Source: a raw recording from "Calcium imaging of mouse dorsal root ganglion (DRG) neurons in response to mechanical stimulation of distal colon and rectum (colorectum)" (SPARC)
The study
The authors harvest mouse colorectum with its spinal nerves and T12 to S1 DRGs, keep them in Krebs solution at 32–34°C, and stimulate the colorectum by distension, mucosal shear flow and then chemicals, to find which DRG neurons respond and where they lie.

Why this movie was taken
It is one of many recordings made to survey responses ganglion by ganglion. It shows a live S1 DRG, still connected to the colorectum, from a 25.1-week female in the saline group. VGLUT2 sensory neurons express GCaMP6f (brighter when calcium rises); only a small share of a ganglion's neurons serve the colon. The stimulus is probably graded distension (15 to 60 mmHg), read from the file name; onset times are not recorded. Widefield. Top: fluorescence as deposited, reduced in size. Bottom: same field, aligned, showing each spot's rise over baseline relative to its surroundings (black none, white 4%), lightly smoothed; it hides field-wide changes, and focus shifts, movement, debris or dust can light it up. 175 frames, one kept in 12 of 2100, so brief events may be missed; no time stamps (complete recordings last about 30 to 35 s); scale unknown.

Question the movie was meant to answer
Do any neurons in this ganglion change their calcium signal during the recording, and if so which and when?

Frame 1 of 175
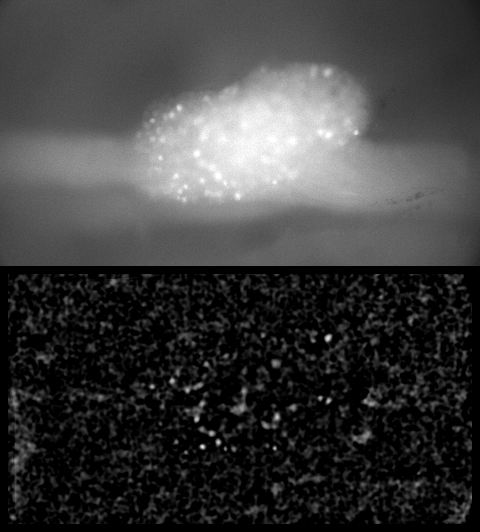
This S1 ganglion is a swelling packed with sensory cell bodies, and the paler band leaving it on both sides is its nerve and root. Each neuron is pseudounipolar: one stem axon splits into a branch to the periphery, for a few cells the colorectum, and a branch toward the spinal cord. When stretch opens mechanosensitive channels in a colonic ending, spikes run up the axon and can invade the soma. There, voltage-gated calcium channels open and GCaMP6f brightens, so the soma reports firing that began in the gut. Distension, if that is the stimulus here, should pick out the few stretch-sensitive afferents, with higher-threshold ones joining as pressure rises.

For now the ganglion looks at rest. Dozens of somata stand out as bright points, mostly near its edges, over a diffuse glow from deeper, out-of-focus neurons. Constant brightness need not mean activity: it may reflect more GCaMP6f, a superficial position or higher resting calcium. In the change map, about a dozen or more of these bright somata sit faintly above baseline together. With a single frame, that could be slightly raised calcium, but shared bleaching or a small focus offset is at least as likely. No single neuron can yet be called a responder.

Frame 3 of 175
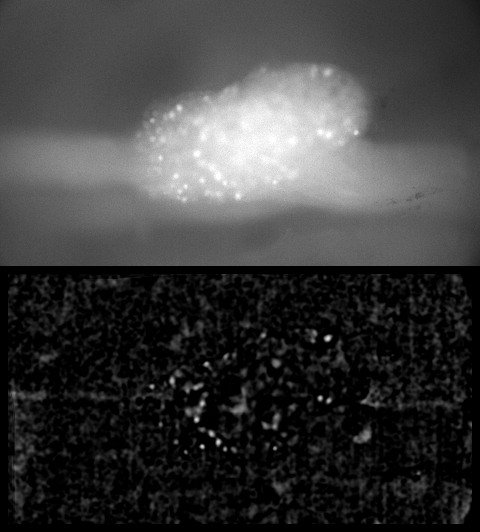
The ganglion shows no new activity: the same somata stay faintly above baseline at nearly the same level, and no neuron rises or drops out on its own. The bright cell at the ganglion's rounded end, the pair near its edge and the row along the lower flank all hold steady. The interval is only about 0.4 s if this is a complete recording. In other neurons, GCaMP6f rises within tens to hundreds of milliseconds of a spike burst and fades more slowly, so a strong burst starting now should have begun to show, whereas slowly decaying calcium could still look flat.

The border of the adjoining nerve or root and a patch on it are also raised. They contain axons rather than rows of cell bodies, so a shared focus or position offset, perhaps with bleaching, is a likelier cause than many neurons firing together. These cells therefore give a provisional resting reference, not a set of responders.

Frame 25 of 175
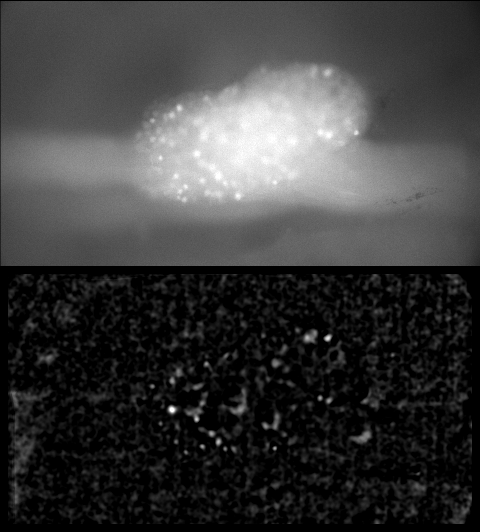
One neuron has now probably fired: a soma in the ganglion's tapered end, away from the rounded end and inconspicuous in the raw fluorescence, goes from little or no rise to the strongest in the field, about 4% above its surroundings. It brightens within about the last five frames, roughly 0.9 s if the recording is complete. Its neighbours and the row along the lower flank stay near their earlier level. The ganglion begins to slide slowly, but only about 0.5 s after the rise starts, so movement did not produce it. A spike burst invading this soma and opening its calcium channels would explain so abrupt and confined a rise. It could be a colonic afferent, but firing that precedes the movement may equally be spontaneous or come from another organ. A close neighbour, deeper into the ganglion, starts slightly raised and fades, perhaps the tail of an earlier transient.

At the rounded end, a patch beside the fainter of the two bright somata rises nearly as strongly, fades and partly recovers in the same place. The first rise comes while the tissue is still and the brighter cell holds steady, so displacement does not explain it. It lies beside the visible soma rather than filling it, so it may be a dim neuron firing in short bursts or drifting debris, and remains a candidate.

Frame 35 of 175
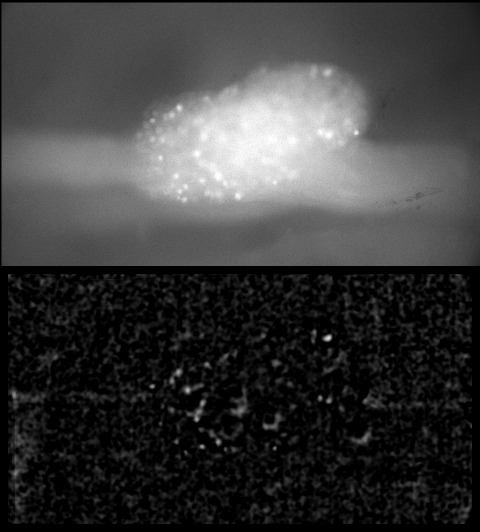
The neuron in the tapered end has stopped firing, or nearly so, and is clearing its calcium. It stays bright briefly, falls to half within about 1 s and has lost about three-quarters of its rise by the end, within about 2 s if the recording is complete. Pumps and exchangers remove calcium from the cytosol, and GCaMP6f fades as it unbinds. This rise and fall, with nearby somata largely steady, strengthens the case for a real transient. It suggests a short burst rather than the sustained discharge expected of a slowly adapting stretch afferent under held distension, though a rapidly adapting afferent or spontaneous firing would also fit.

As it fades, the close neighbour that began the recording slightly raised brightens over about 1 s and stays moderately raised. Its rise starts almost 1 s after the ganglion began to slide, and the slow slide continues here, so it could be answering whatever moves the tissue. It is probably a second, weaker responder, with the caution that it lies on the rim of a shifting speck; DRG somata lack conventional synapses on one another, so separate input is likelier than relay. At the rounded end, the candidate patch fades to background while the bright cell beside it holds, as a second short transient or passing debris would.

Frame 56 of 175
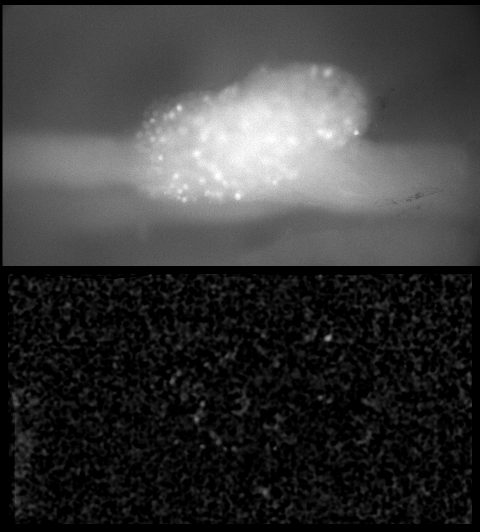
The ganglion shows no convincing new firing over these roughly 4 s (if the recording is complete). The weaker responder in the tapered end holds for about half a second more, then loses its rise over about 2 s and does not regain it when the other somata do. That separates it from the shared movement and fits a finite burst followed by calcium clearance. Its larger neighbour shows no second burst, so neither cell behaves like an afferent discharging steadily under held stretch.

The other raised somata dim together, return, then nearly vanish together, and the borders of the adjoining nerve follow. They track the ganglion's position: its slow slide ends, it slips partly back for about 1.5 s, then slides farther than before, and the cell bodies blur with each slide. Separate sensory neurons would hardly load and clear calcium in such unison, so this is position and focus, not calcium. Two other recordings of this ganglion slide, slip back and slide again at nearly the same times, so a programmed stimulus pulling on it, probably distension, is likelier than random bath flow.

Beside the bright cell at the rounded end, the candidate patch briefly brightens in its earlier place and fades again. This overlaps the slip back, so it remains unconfirmed.

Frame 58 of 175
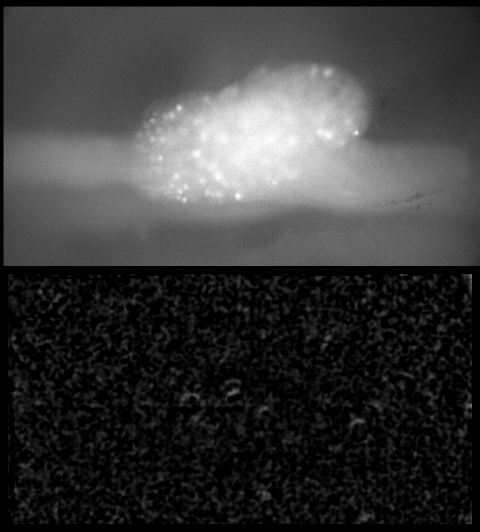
No neuron in this ganglion shows new firing; the tissue is completing its second, larger slide, over only about 0.4 s if the recording is complete. The somata that remained faintly raised along the lower flank fade into the background, and the bright cell at the rounded end, steady for much of the movie, loses about half of its rise with them. Separate sensory neurons would be unlikely to clear calcium in step this quickly, so the loss supports the view that their elevation came from focus or position rather than firing.

Thin arcs now strengthen in the middle of the ganglion, and a small patch appears on the nerve beside the rounded end. A soma filling with calcium should brighten as a rounded spot, so these crescents are probably displaced edges or dust showing as the tissue shifts. The two earlier responders in the tapered end stay quiet, with no sign of a second burst.

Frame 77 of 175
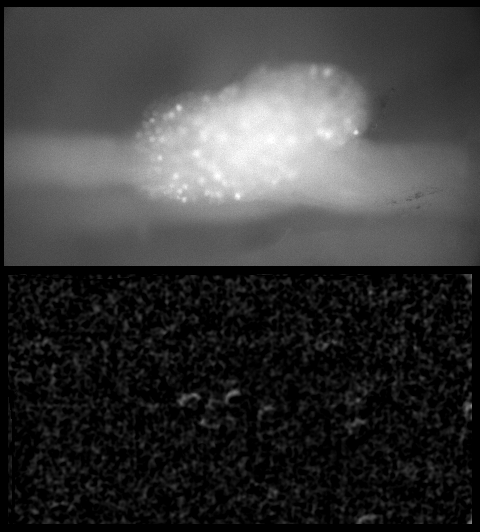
No neuron in this ganglion shows a convincing calcium rise over about 3.5 s, if the recording is complete. The two earlier responders in the tapered end stay at background. The ganglion meanwhile holds its new position almost perfectly still, as it does at this time in two other recordings, which is what a held distension pulling on its nerve would do. If so, the stretch is not driving a detectable sustained response in the somata in focus, and the cells that fired earlier do not follow it; low-rate firing, deeper cells or very brief events could still be missed.

At the upper edge of the rounded end, the pair of bright somata flickers weakly and fades each time, too little to separate from noise or drifting debris. The crescents in the middle of the ganglion persist, and similarly curved ones lie on the adjoining nerve and in the background beyond it, where there are no sensory somata. This strengthens the dust explanation: the tissue is held away from its earlier position, so that fixed specks show as arcs after alignment.

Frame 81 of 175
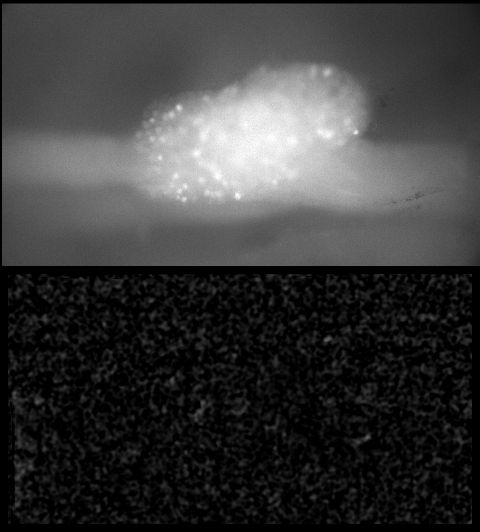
No neuron in the ganglion shows a convincing calcium rise in this interval, about 0.8 s if the recording is complete, and the two earlier responders in the tapered end stay quiet. What changes is the tissue's position: it holds still for most of the interval, then jumps back in the last step, as the shift of the image border around the aligned ganglion shows. With that jump the crescents over the ganglion give way to much fainter ones curving the opposite way, and the one in the background beyond the nerve vanishes. Calcium clearance would not do this at sites with and without somata together, so it supports the dust explanation.

The ganglion had been held displaced for about 4 to 5 s. That matches the 5-s pressure steps delivered through computer-controlled valves in published work on this preparation (PMC6513768), so the jump probably marks the release of a distension. A faint point at the bright pair on the rounded end appears with it, so it is no evidence of firing yet.

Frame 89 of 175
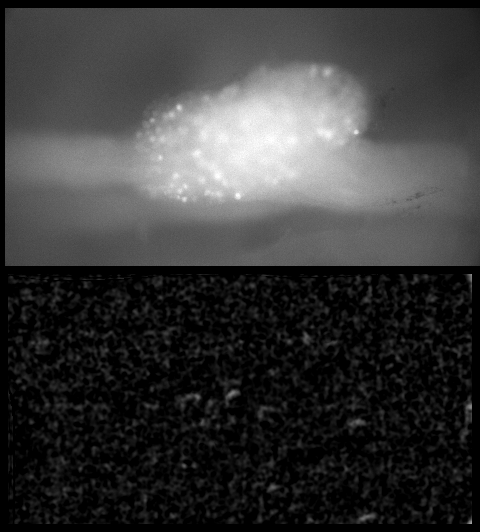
No neuron in the ganglion shows a convincing calcium rise over about 1.4 s, if the recording is complete, and both earlier responders in the tapered end stay quiet. The ganglion rests for a little over 1 s, then slides again within the last two frames, slightly farther than the time before. A third slide of this kind, after a short rest, fits rising pressure steps tugging the ganglion through its nerve better than random bath flow, and two other recordings of this ganglion show it at the same moment. If that is right, neither early responder answers its onset.

The crescents strengthen while the tissue rests, nearly disappear as it moves, then return curving the opposite way at slightly different places. A neuron filling with calcium would stay on its soma, whereas a fixed speck would behave like this if the tissue passed through its usual position to the other side. The brighter soma of the pair at the rounded end lights and fades with them, so it is probably not firing. The patch beside its fainter partner brightens only midway through the rest and spreads wider than a cell body, so it stays unexplained.

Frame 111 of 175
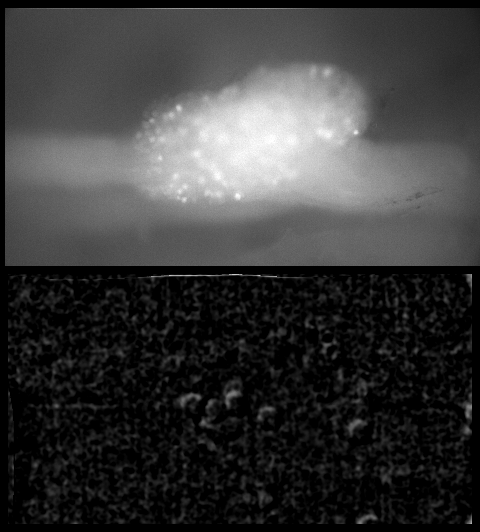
No neuron in this ganglion shows a convincing calcium rise over about 4 s, if the recording is complete. The two early responders in the tapered end have now stayed quiet for most of the time since their bursts, so their firing looks like isolated events. The ganglion is held at its new position throughout, probably by a further pressure step, and neither soma reports discharge during it; published low- and high-threshold colorectal afferents would be expected to respond to the higher steps (PMC6513768). Weak firing below detection remains possible.

The crescents get stronger and keep their reversed curve, including those on the nerve and in the background beyond it, as fixed specks would while the tissue stays offset.

At the rounded end, the brighter soma shows a dark centre with a weak rim. Calcium filling the cytosol should brighten the whole cell body, so this more likely reflects defocus, which weakens the case for firing there. Beside it, a patch lights for under 1 s late in the interval. It is elongated and slides by about half a cell width as it fades, so drifting debris is likelier than a soma filling with calcium.

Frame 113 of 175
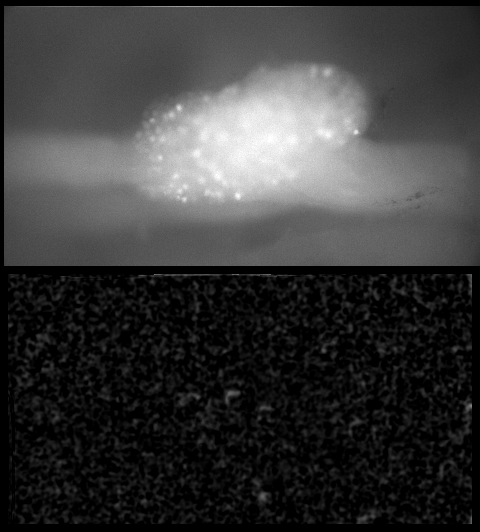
No neuron in the ganglion shows a convincing calcium rise over about 0.4 s (if the recording is complete), and the two early responders in the tapered end remain quiet. Instead, the tissue starts back toward its usual position: little changes in the first step, then in the second the border around the aligned ganglion shifts. With that shift, the crescents over the ganglion and those on the nerve and in the background weaken together, keeping the same curve, as fixed specks should when the offset shrinks without reversing.

The rims around the bright pair at the rounded end almost vanish in the same step, which supports misalignment over calcium there. A small spot beyond the ganglion's lower flank persists, but it lies outside the cell bodies, so it is probably debris or dust. The return comes 4 to 5 s after the tissue last slid, as the previous one did, so it probably marks another pressure step ending rather than a chance sway.

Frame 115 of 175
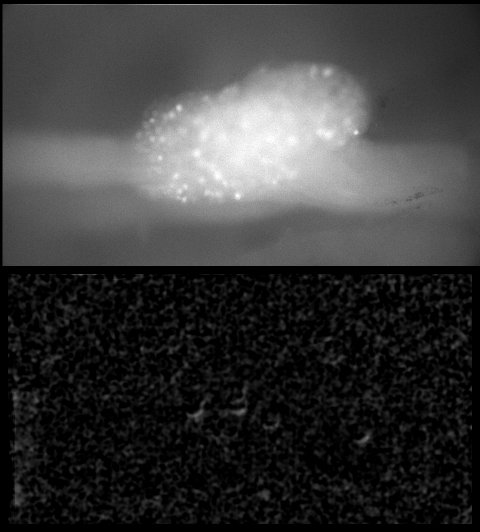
No neuron in this ganglion shows a convincing calcium rise over about 0.4 s (if the recording is complete). The two early responders in the tapered end and the bright pair at the rounded end stay near background. Instead, the ganglion finishes the return begun in the last note, passes through its usual position and settles. The crescents over mid-ganglion reappear at slightly different places, now curving the opposite way, and another strengthens on the nerve beside the rounded end. The move is complete in the first step, and the arcs sharpen as the tissue comes to rest, as fixed specks would under an offset that has reversed.

The far end of the nerve or root beyond the tapered end also looks raised, but only in a strip along the field's edge. Axons firing together should brighten further along their length, so uneven illumination at the displaced border is likelier. The ganglion returns to nearly the position of the previous rest, which fits release of a pull by the attached gut better than swaying in the bath. No soma fires as the pull ends.

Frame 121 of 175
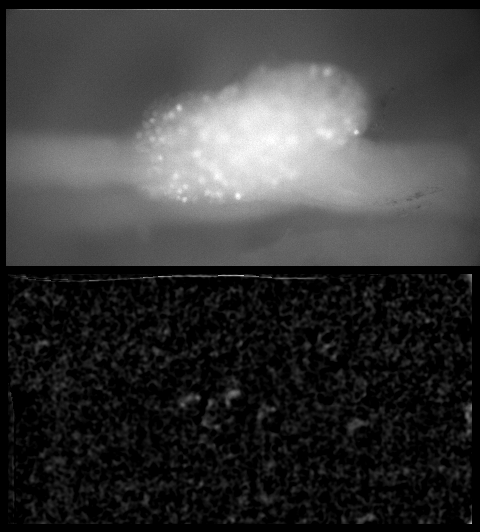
No neuron in this ganglion shows a convincing calcium rise over about 1.2 s (if the recording is complete), and the two early responders in the tapered end remain quiet. Instead, the ganglion rests, then slides out again in a single step, farther than at any time before. The crescents hold for most of the interval, nearly vanish in the second-last step, and reappear in the last as broader patches curving the opposite way, while the border around the aligned tissue jumps.

Two of these patches, over mid-ganglion, look rounded enough to pass for somata, but another appears with them on the nerve, which lacks rows of cell bodies, so fixed specks remain likelier than firing. The raised strip at the far end of the nerve or root disappears with the slide and a weaker one appears at the opposite border, supporting uneven illumination over axonal activity. This is the fourth slide, each reaching a little farther, after a rest of the same length as the last. That fits the four rising pressures of graded distension (PMC6513768), and two other recordings of this ganglion repeat it at the same moment. If so, the highest pressure recruits no visible soma at its onset.

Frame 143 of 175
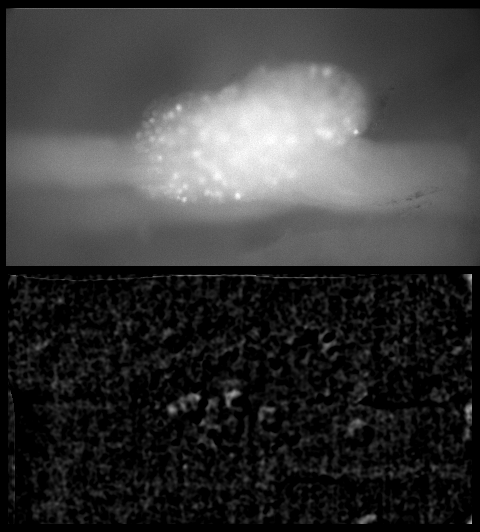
The neuron that fired first in the tapered end may be starting to fire again at the end of this interval of about 4 s (if the recording is complete). A small rounded spot appears in about the last 0.8 s at the same place as the earlier strongest responder, to well within one cell width, beside the mid-ganglion crescent nearest that end. Before that, this site was at background. The tissue is held still at its offset and the other crescents barely change as the spot appears, so displacement does not readily explain it. A spike burst loading one soma with calcium would fit. The spot is still no brighter than the crescents and the neighbouring arc changes shape with it, so it counts as probable until it persists, or decays as GCaMP6f does. If the tissue is being held by a pressure step, the rise begins more than 3 s into it, too late for a response to its onset.

Otherwise the ganglion has stayed displaced after its slide. The two rounded patches over mid-ganglion have sharpened into arcs, supporting fixed specks, and the bright soma at the rounded end again shows a dark centre with a thin rim. Faint bands along the nerve's borders fit the same offset better than axonal activity.

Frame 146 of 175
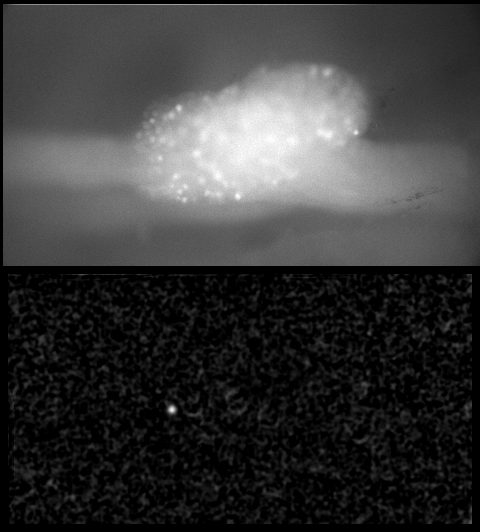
The neuron in the tapered end is now very probably firing for a second time: its soma keeps gaining calcium and becomes the strongest signal in the field. The spot stays exactly where the first burst was and climbs through this interval of about 0.6 s (if the recording is complete), more slowly than before. In the last step the ganglion jumps back toward its usual position, and the crescents and the rims around the bright pair fade almost to background. A speck's edge should have faded with them, so this resolves the earlier doubt in favour of a real transient.

Calcium is still entering faster than pumps and exchangers remove it, probably because spikes keep invading the soma, though sharper focus may exaggerate the last step. The rise began before the jump, so the jump cannot have triggered it. If the jump is the release of a distension, this neuron fires across that release and is not following the stretch. No neighbour joins in. Spontaneous firing, or input from somewhere other than the distended gut wall, fits this better than a colonic stretch afferent.

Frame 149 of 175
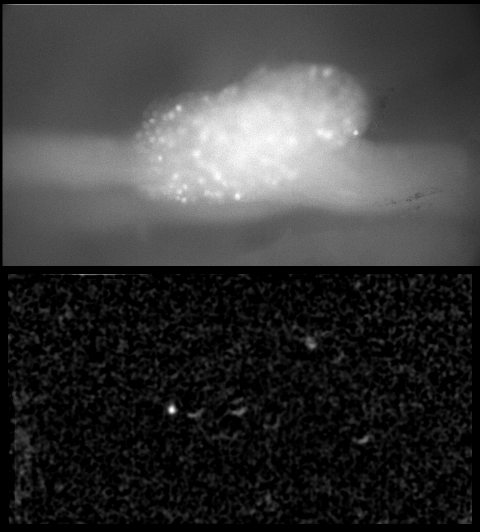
The firing neuron in the tapered end keeps its calcium high, so spikes probably still reach its soma, or the burst has just ended and clearance has barely begun. Its signal, about 4% above its surroundings, matches the peak of its first burst and stays near the top of the display scale through about 0.6 s (if the recording is complete). It narrows slightly at the end, which is too little to call decay. The ganglion now rests where it jumped to, and the crescents reappear curving the other way. That this soma stays bright through both their loss and their return further supports calcium over displacement, and that it stays bright after the tissue is released shows its firing does not depend on a held stretch.

A second signal emerges at the upper part of the rounded end, next to the bright pair, and grows stepwise while the tissue rests, as one soma loading calcium might. It is much weaker, irregular in outline, and lies about half a cell width from where earlier patches lit, over no distinct soma. Drifting debris is therefore at least as likely as a second neuron.

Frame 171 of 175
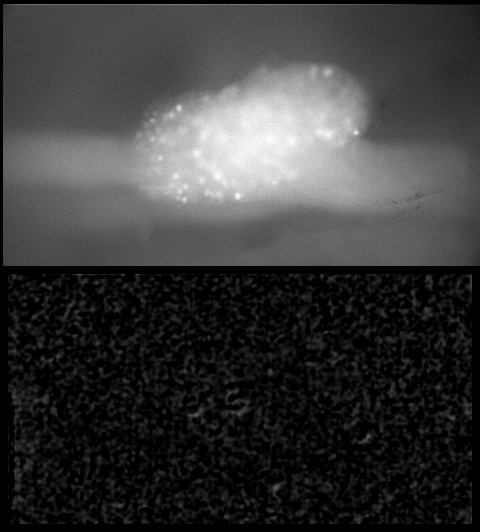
The firing neuron in the tapered end has stopped and cleared its calcium. Its soma stays strong for a little over 1 s (if the recording is complete), then loses more than half of its signal over roughly 0.7 s and is near background within about another second. The crescents change little while it fades and the tissue lies still, so displacement does not explain the loss. The long plateau probably means repeated spikes kept calcium entering against the pumps and exchangers, which restored the resting level once firing ended. The whole transient lasts roughly 4 to 5 s, against about 3 s for the first burst of the same soma. It began while the tissue was held and continued well after release, so it does not follow the probable pressure step; spontaneous firing or an unrelated input fits better.

The patch at the bright pair on the rounded end vanishes within about 0.7 s. A similar patch comes and goes beyond the lower flank, where there are no cell bodies, so drifting debris could explain both; a very short transient remains possible. No other soma joins in, and activity in this ganglion stays sparse.

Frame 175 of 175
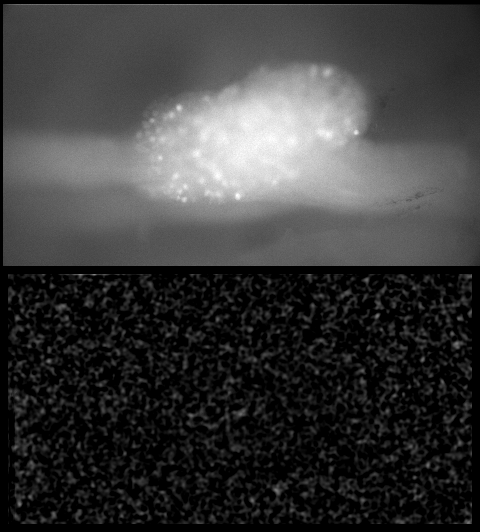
The ganglion ends the recording at rest: no soma shows a convincing calcium rise over about 0.8 s (if the recording is complete), and the neuron in the tapered end stays near background. Its calcium has therefore stayed low since its second burst, with no sign of renewed firing. The tissue lies still to the end. The last view is grainier only because less averaging in time is possible at the end of a recording; this partly hides the crescents and could hide weak signals, but it says nothing about calcium.

Over the whole movie, one neuron in the tapered end fired twice, early and near the end, and a close neighbour probably fired once, more weakly, just after the first burst. A patch at the rounded end that lit repeatedly stays unresolved. All were finite events, and no soma showed sustained discharge. The ganglion itself moved in four held steps that probably mark graded distension, and the clearest neuron followed none of them: its first burst began just before the first step, it was silent through the second and third, and its second burst straddled the end of the fourth. It therefore does not behave like a colonic stretch afferent, and spontaneous activity or input from another organ is likelier.

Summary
Sensory neurons of this S1 ganglion carry signals from peripheral endings, some in the colorectum, toward the spinal cord. Spikes that invade a soma open calcium channels, GCaMP6f brightens, and pumps and exchangers then restore resting calcium. Times below assume a complete 30–35 s recording.

The ganglion was mostly quiet. One neuron in the tapered end probably fired at about 3.5–5 s (frames 20–26), rose about 4% and had cleared most of its calcium by 6–7 s (frame 35). As it faded, a close neighbour rose more weakly and was back at rest by frame 48. No convincing firing followed for roughly 16–18 s. Then the first neuron fired again: it began to load calcium at about 24–28 s (frame 140), peaked near frame 147, held a plateau to 156 and was at rest by 166. No soma showed sustained discharge.

Meanwhile the ganglion slid out and back four times, held out at about frames 24–47, 56–80, 88–112 and 121–145, a little farther each time. Shared dimming of bright somata and the crescents came from this movement and fixed specks, not calcium. Two other recordings of this ganglion repeat the timetable to within a frame or two. The 4–5 s holds match published 5-s pressure steps of 15 to 60 mmHg (PMC6513768), so they are probably the distensions.

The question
Yes: one neuron clearly changed its calcium twice, at frames 20–37 and 140–165, in the same soma, with time courses that do not follow the movement. A close neighbour probably changed once (frames 28–48), with lower confidence because it is weak and lies on a speck's rim. A patch at the rounded end rose near frames 14, 25 and 48 in one place, the first time while the tissue was still, and later in shifting places; it may be a dim neuron or debris. If the held slides are the distensions, the clear neuron is not tracking them: its first burst began about 0.5 s before the first slide, it stayed silent through the second and third, and its second began over 3 s into the fourth and outlasted it. The neighbour's rise fell within the first hold but did not recur in the others. Neither fits low-threshold afferents, which respond at all four pressures, or high-threshold ones, which respond at the higher ones (PMC6513768). Deep, weak or very brief responses could be missed, and nothing here shows which organ any cell serves.

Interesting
1. One soma fired twice about 21–24 s apart, reaching nearly the same peak but lasting about 3 s and then 4–5 s. This suggests slow spontaneous bursting or input unrelated to pressure, with the longer plateau reflecting a longer spike train. Confidence is high that it is the same cell, moderate that pressure did not drive it. Long recordings without stimulus, then with the nerve cut or blocked, would separate spontaneous from peripheral firing.

2. Its neighbour rose as the first burst faded. They could share a peripheral target, the neighbour could be answering the first pressure step, or they could be coupled through satellite glia. In mouse ganglia, dye coupling of neurons to the glia around neighbouring neurons was absent at 3 months and 3–23% at 8–24 months (PMC9916822); this mouse was about 6 months old. Confidence is low: one weak event, not repeated when the first cell fired again. Repeated trials, gap-junction blockers and colonic retrograde tracing would test it.

3. The ganglion's movement may serve as a stimulus clock where onset times were not recorded. Its four steps, their shared timing in three recordings and their absence in one mucosal shear recording from another animal point to a programmed pull from the distended gut. Confidence is high that the movement is programmed, moderate that it is the pressure itself. A synchronised pressure trace would settle it.

